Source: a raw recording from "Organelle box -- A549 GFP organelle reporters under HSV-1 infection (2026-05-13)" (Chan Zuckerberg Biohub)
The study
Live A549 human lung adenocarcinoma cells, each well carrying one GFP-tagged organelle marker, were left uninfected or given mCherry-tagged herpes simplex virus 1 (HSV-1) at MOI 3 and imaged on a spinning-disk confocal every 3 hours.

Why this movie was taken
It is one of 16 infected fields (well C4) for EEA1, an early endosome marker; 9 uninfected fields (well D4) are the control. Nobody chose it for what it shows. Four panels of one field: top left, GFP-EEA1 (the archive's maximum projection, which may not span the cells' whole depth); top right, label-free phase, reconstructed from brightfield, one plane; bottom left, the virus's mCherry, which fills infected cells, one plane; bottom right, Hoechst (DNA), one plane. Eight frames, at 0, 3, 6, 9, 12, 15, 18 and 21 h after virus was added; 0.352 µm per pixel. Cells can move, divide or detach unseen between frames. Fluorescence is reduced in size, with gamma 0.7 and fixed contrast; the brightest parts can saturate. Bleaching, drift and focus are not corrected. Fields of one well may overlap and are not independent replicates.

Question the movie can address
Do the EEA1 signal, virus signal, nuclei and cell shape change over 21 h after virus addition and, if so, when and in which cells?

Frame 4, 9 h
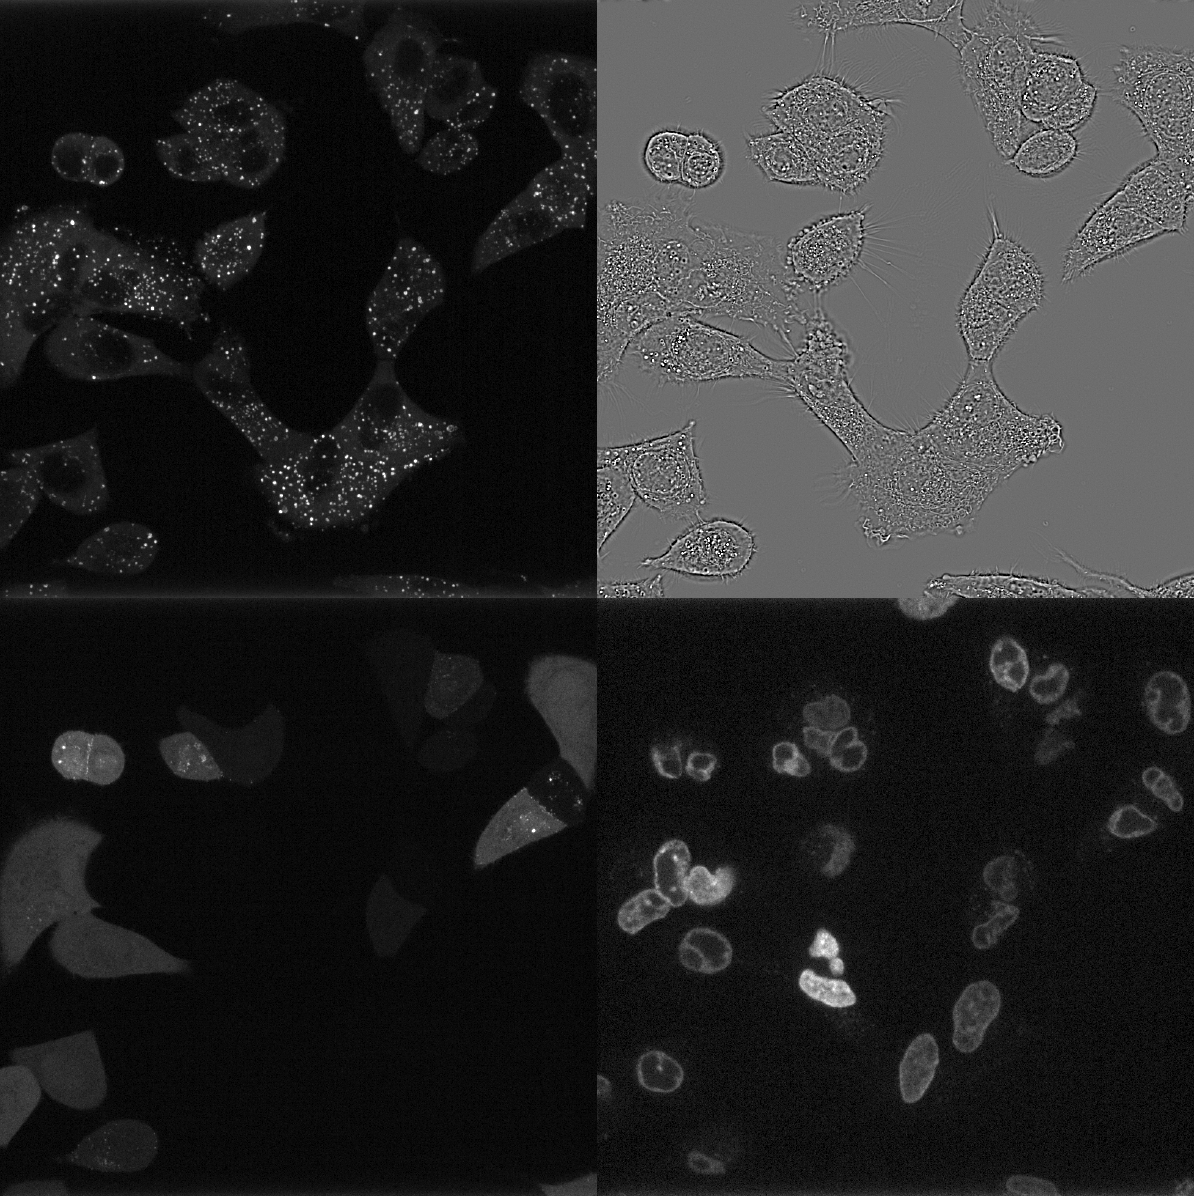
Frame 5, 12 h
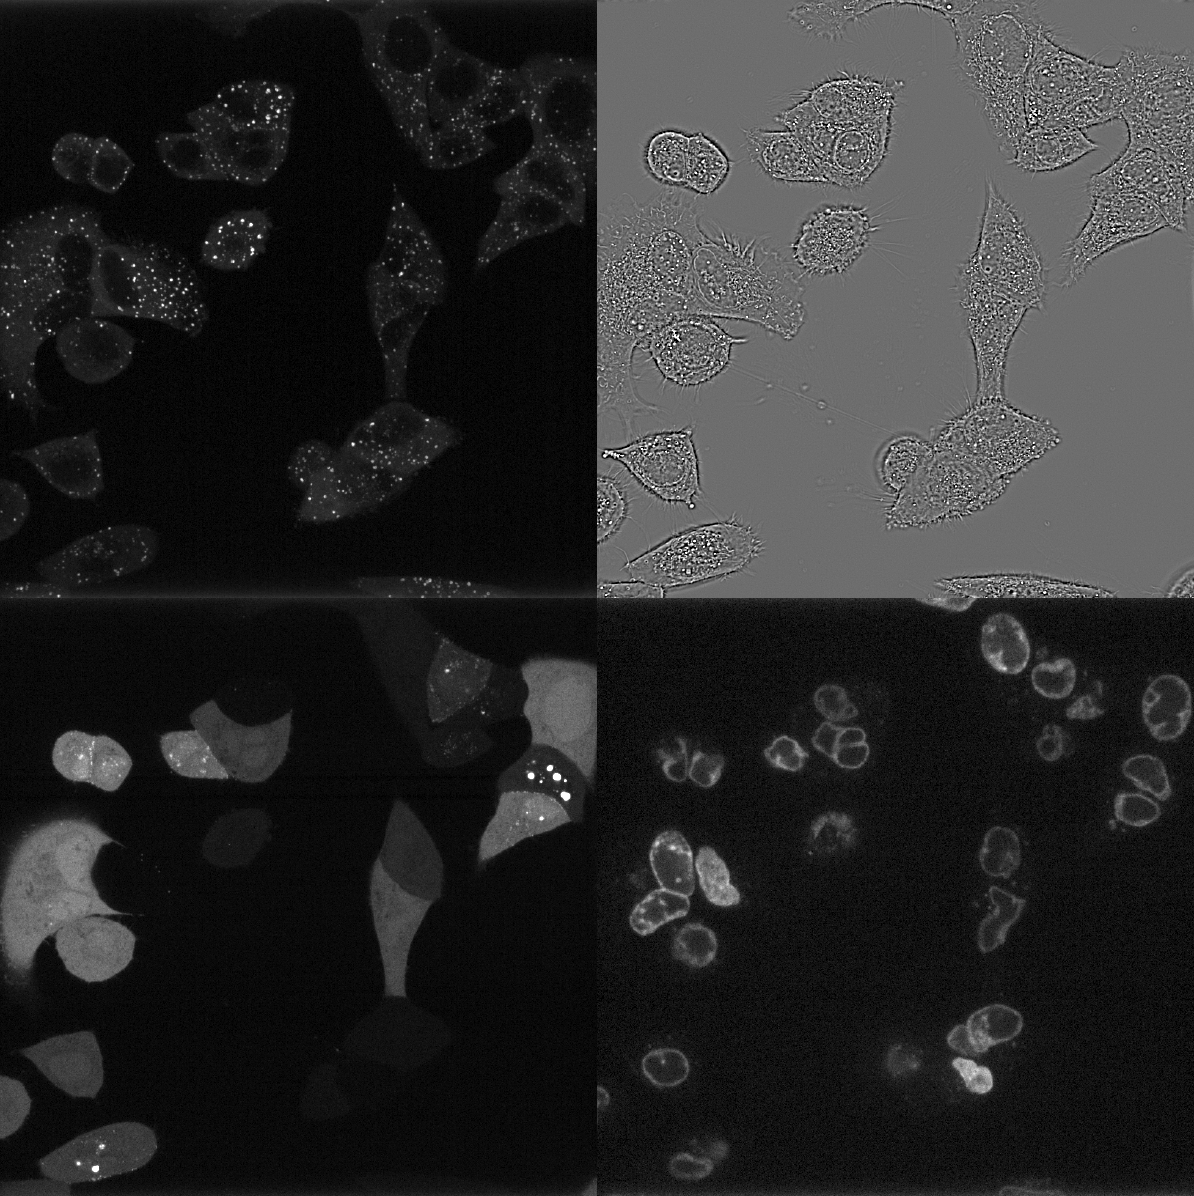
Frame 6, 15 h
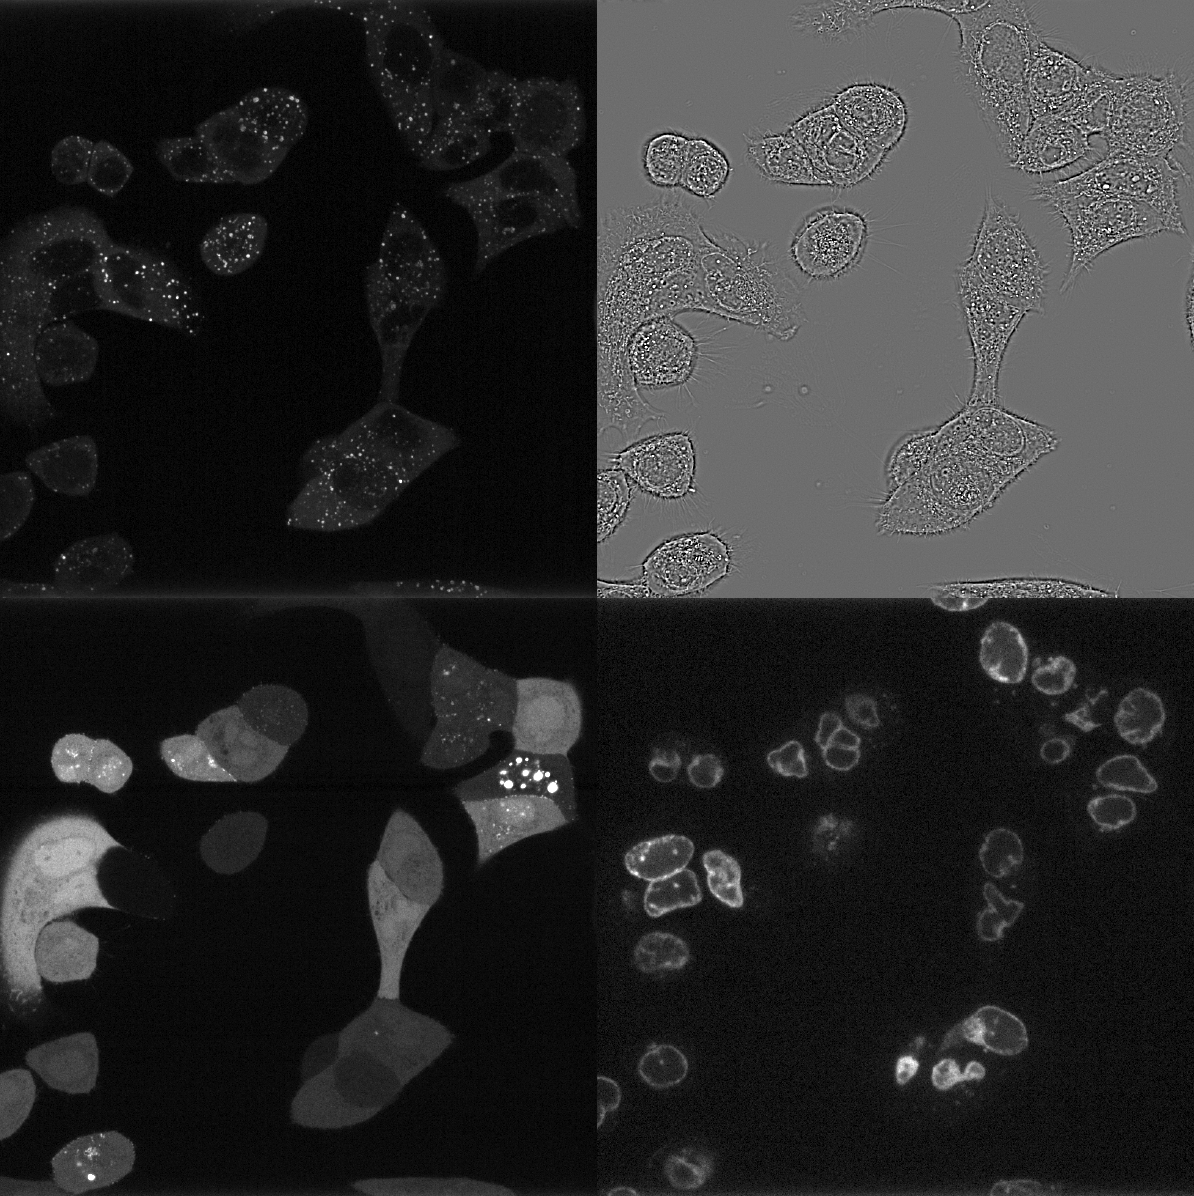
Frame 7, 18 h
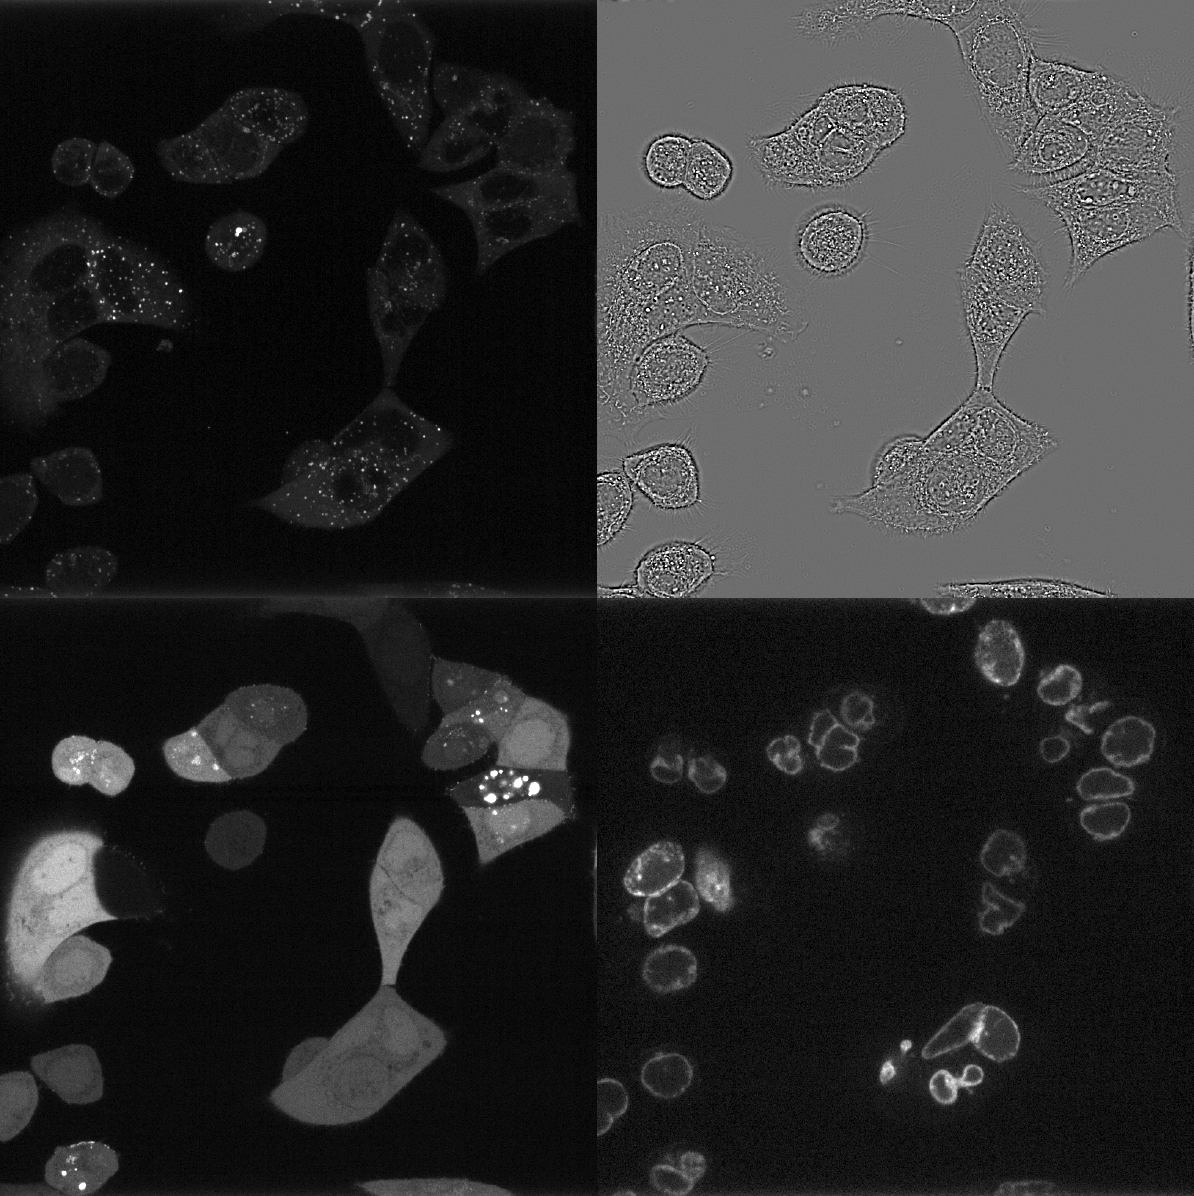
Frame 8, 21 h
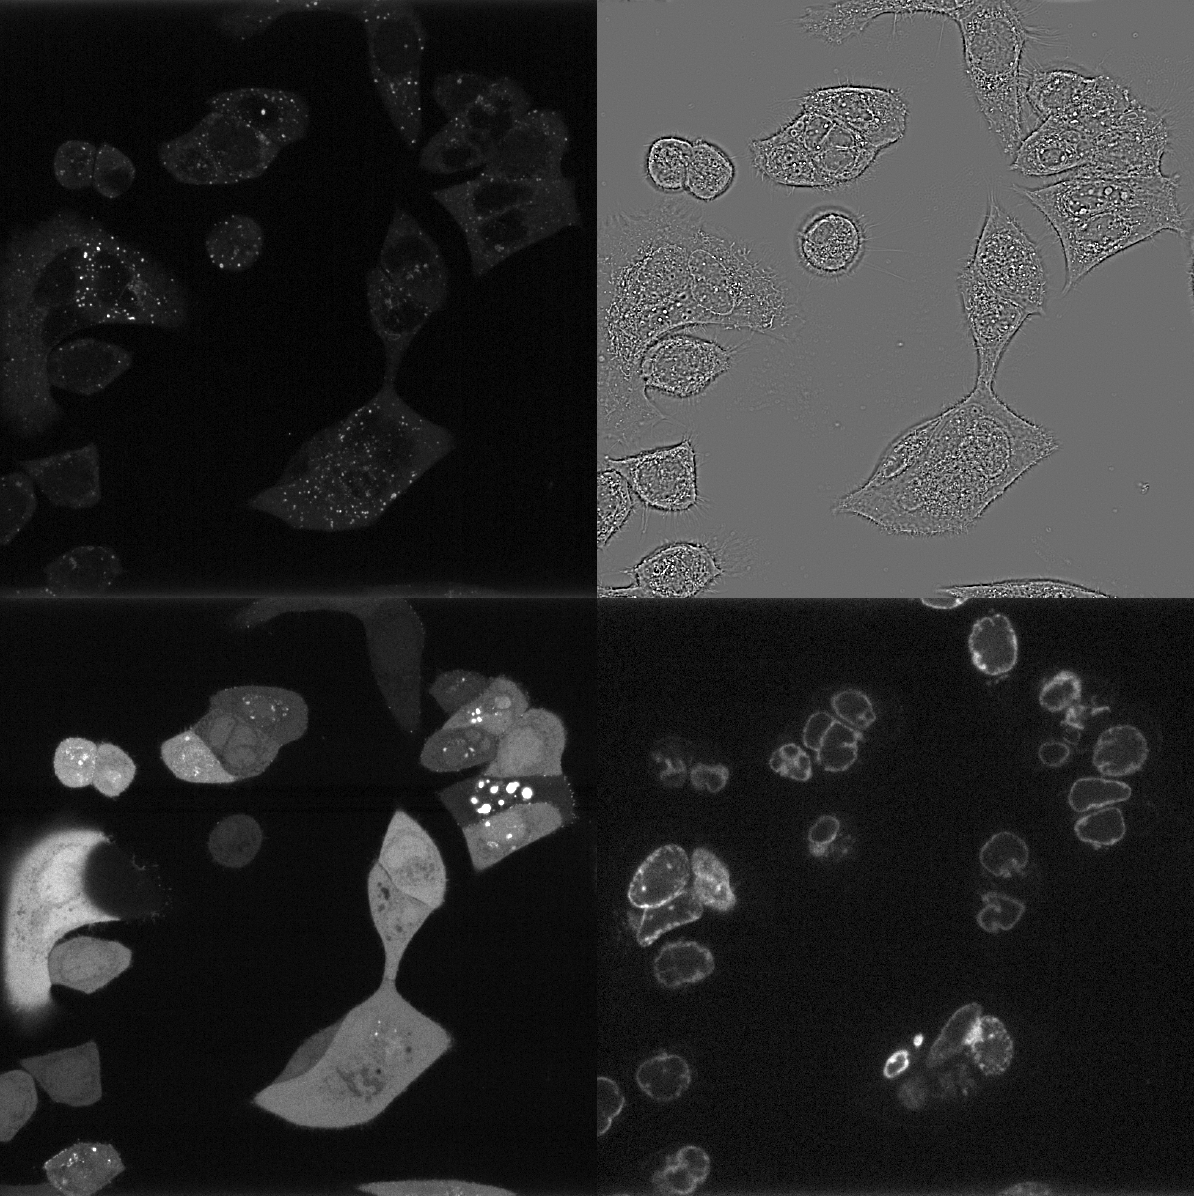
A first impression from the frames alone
Large mCherry bodies grow inside the nucleus of a cell with very little diffuse reporter. Seen: small nuclear specks at 9 h become several bright round bodies about 3 µm across by 12 h and about 4 µm by 18-21 h. The rest of this cell stays darker than its touching neighbours. The notes record matching dense bodies in phase and no EEA1 counterpart. Established: HSV-1 replication compartments are nuclear and may coalesce, but free mCherry is expected to fill the cell. Inference: something in this nucleus captures or concentrates the reporter, and the bodies grow by fusion or recruitment. Candidates are an aggregated or misfolded reporter, a truncated viral fusion product, or a condensate made when infection stalls. The low diffuse pool may be depleted by the bodies, or the cell may express a different reporter variant.

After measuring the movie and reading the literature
Virus reporter clumps inside some infected nuclei
In one herpes-infected lung cell much of the red virus reporter gathers into bright balls in the nucleus instead of filling the cell evenly, which resembles known clumping of fluorescent-tagged capsid protein, although what carries the tag here was not tested.

What was not tested comes first: no measurement here identifies the protein carrying the tag, and the record does not name the virus construct.

The observation holds in one cell. Between two brightly filled neighbours it shows mCherry specks at 9 h, bodies of 2.3-3.4 µm at 12 h and up to about 4.5 µm at 18 h (3.9-5.0 µm depending on threshold). They lie inside a Hoechst rim of marginalised chromatin, with no counterpart in GFP or Hoechst. The mCherry is a single plane, so projection did not create them; clipping inflates their size and hides late growth.

Diffuse reporter is about a third of the neighbours', yet it rises slightly while bodies grow, against bodies draining a free pool. Bodies plus diffuse signal make at least three quarters of a neighbour's in-plane total. The reporter is mostly located differently rather than missing.

Smaller nuclear foci are common: 22 of 122 segmented nuclear objects across four infected fields of one well, against 0 of 119 nuclei in two uninfected fields. The extreme form is 1 cell in those four fields.

Discrete mCherry dots at cell edges would suit labelled virus particles. Eleven lie along the body cell's free edge at 21 h, and more at its junction with the lower neighbour at 9 h. A cell-by-cell test was mixed. Among low-diffuse nuclei, those with foci had more dots (mean 2.8, n=5, all from the main field) than those without (0.66, n=47; p=0.0003, nuclei not independent). But 6 of the 7 nuclei with four or more dots have no foci. The dots may have come from neighbours, so they suggest labelled particles exist in the well and do not show that this cell makes them.

The best reading, inferred at about 65%, is mCherry joined to a virion protein, probably VP26. HSV-1 with fluorescent VP26 forms large nuclear aggregates that are neither replication compartments nor PML bodies (PMC3432071). Smooth, mixed and body-dominated cells side by side would fit a stock holding free and fused reporter, as in a deliberate pseudorabies mixture (PMC3116869), but one virus yielding both forms, or free mCherry entering a condensate, is not excluded.

What is new is small: such bodies seen live in A549 cells, in a minority of nuclei. The practical point is a caution: mCherry brightness in this well combines more than one reporter location. The construct's identity, or VP5 and ICP8 staining, would settle it.

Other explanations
1. Free mCherry captured by replication compartments or a viral condensate (about 18%). For: nuclear, round, growing; edge dots are not firmly tied to foci cells. Against: two touching, infected neighbours keep mostly smooth nuclear mCherry; diffuse signal does not fall as bodies grow; it does not explain edge dots.
2. Misfolded or truncated mCherry aggregate without a capsid link (about 13%). For: dense, bright, rare in extreme form. Against: nuclear foci in 22 of 122 nuclear objects; does not explain edge dots.
3. Dead material, autofluorescence or bleed-through (under 2%). Against: absent from GFP and Hoechst and from uninfected fields; the cell stays attached and spread.
4. Bodies above or below the nucleus (about 2%). mCherry and Hoechst slices place them inside the rim at four times; no z-stack was available.
5. Stalled infection: not testable here. Marginalised chromatin argues against an early block only.

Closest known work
Nearest: PMC3432071 (opened). HSV-1 with fluorescent VP26 forms large nuclear aggregates, with tagged dots in cytoplasm; timing depends on tag, cell type and infection stage. It cites mRFP-VP26 strains of HSV-1 and pseudorabies virus with nuclear aggregates, and "assemblons" prominent at 16 h. The aggregates exclude ICP8 and are neither replication compartments nor PML bodies. Same: virus, nuclear bodies, timing. Differs: construct known, mainly Vero cells, fixed time points, no smooth-filled cells alongside. Left as new: only that such bodies appear live in A549 cells of this archive, in a minority of cells, beside smooth-filled neighbours.
PMC5977239 (opened): reviews VP26-fusion aggregates and reversion to non-fluorescent virus; its own HSV-2 mNeonGreen virus shows none.
PMC3116869 (opened): pseudorabies mRFP-VP26 is nuclear with cytoplasmic puncta while a second virus's reporter fills the cytoplasm; deliberate mixture, neurons.
PMC12716837 (opened): eYFP-VP26 marks HSV-1 nuclear capsids and particles between cells; no large bodies in the passages read.
PMC12262588 (opened): HSV-1 fluidises the nucleus and permits condensates; no matching reporter bodies in the passages read.
PMC8123221 (abstract only): ICP4 condensates, a rival mechanism.

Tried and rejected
Edge dots as proof that this cell releases labelled virus: rejected. Assigning dots to the nearest nucleus gave 2 to the body cell (it misassigns at junctions), and 6 of 7 nuclei with 4 or more dots lack foci.
Earlier spot tallies (11/25, 6/34, 8/27, 6/39) include cell-edge artefacts; a check uses a stricter round-spot test (22 of 122), still not hand-curated in the brightest cells.
C_4_10 dim cell (y 139, x 105) as a second example: rejected. Chromatin not marginalised, bodies outside or at the edge of the nucleus. It and the far-left dark cell here may carry particles from neighbours.
Fusion of bodies: not shown, given 3 h gaps and one plane. Depletion of diffuse signal: tested, not seen. Phase match: weak.
Raw-data processing: mCherry is one plane, so the bodies are not a projection artefact, and no averaging was used. Fixed contrast, gamma and clipping inflate size and flatten the late time course; I linearised gamma but cannot undo clipping. The 3 h sampling could hide fusion. Only 4 of 16 infected fields were opened.

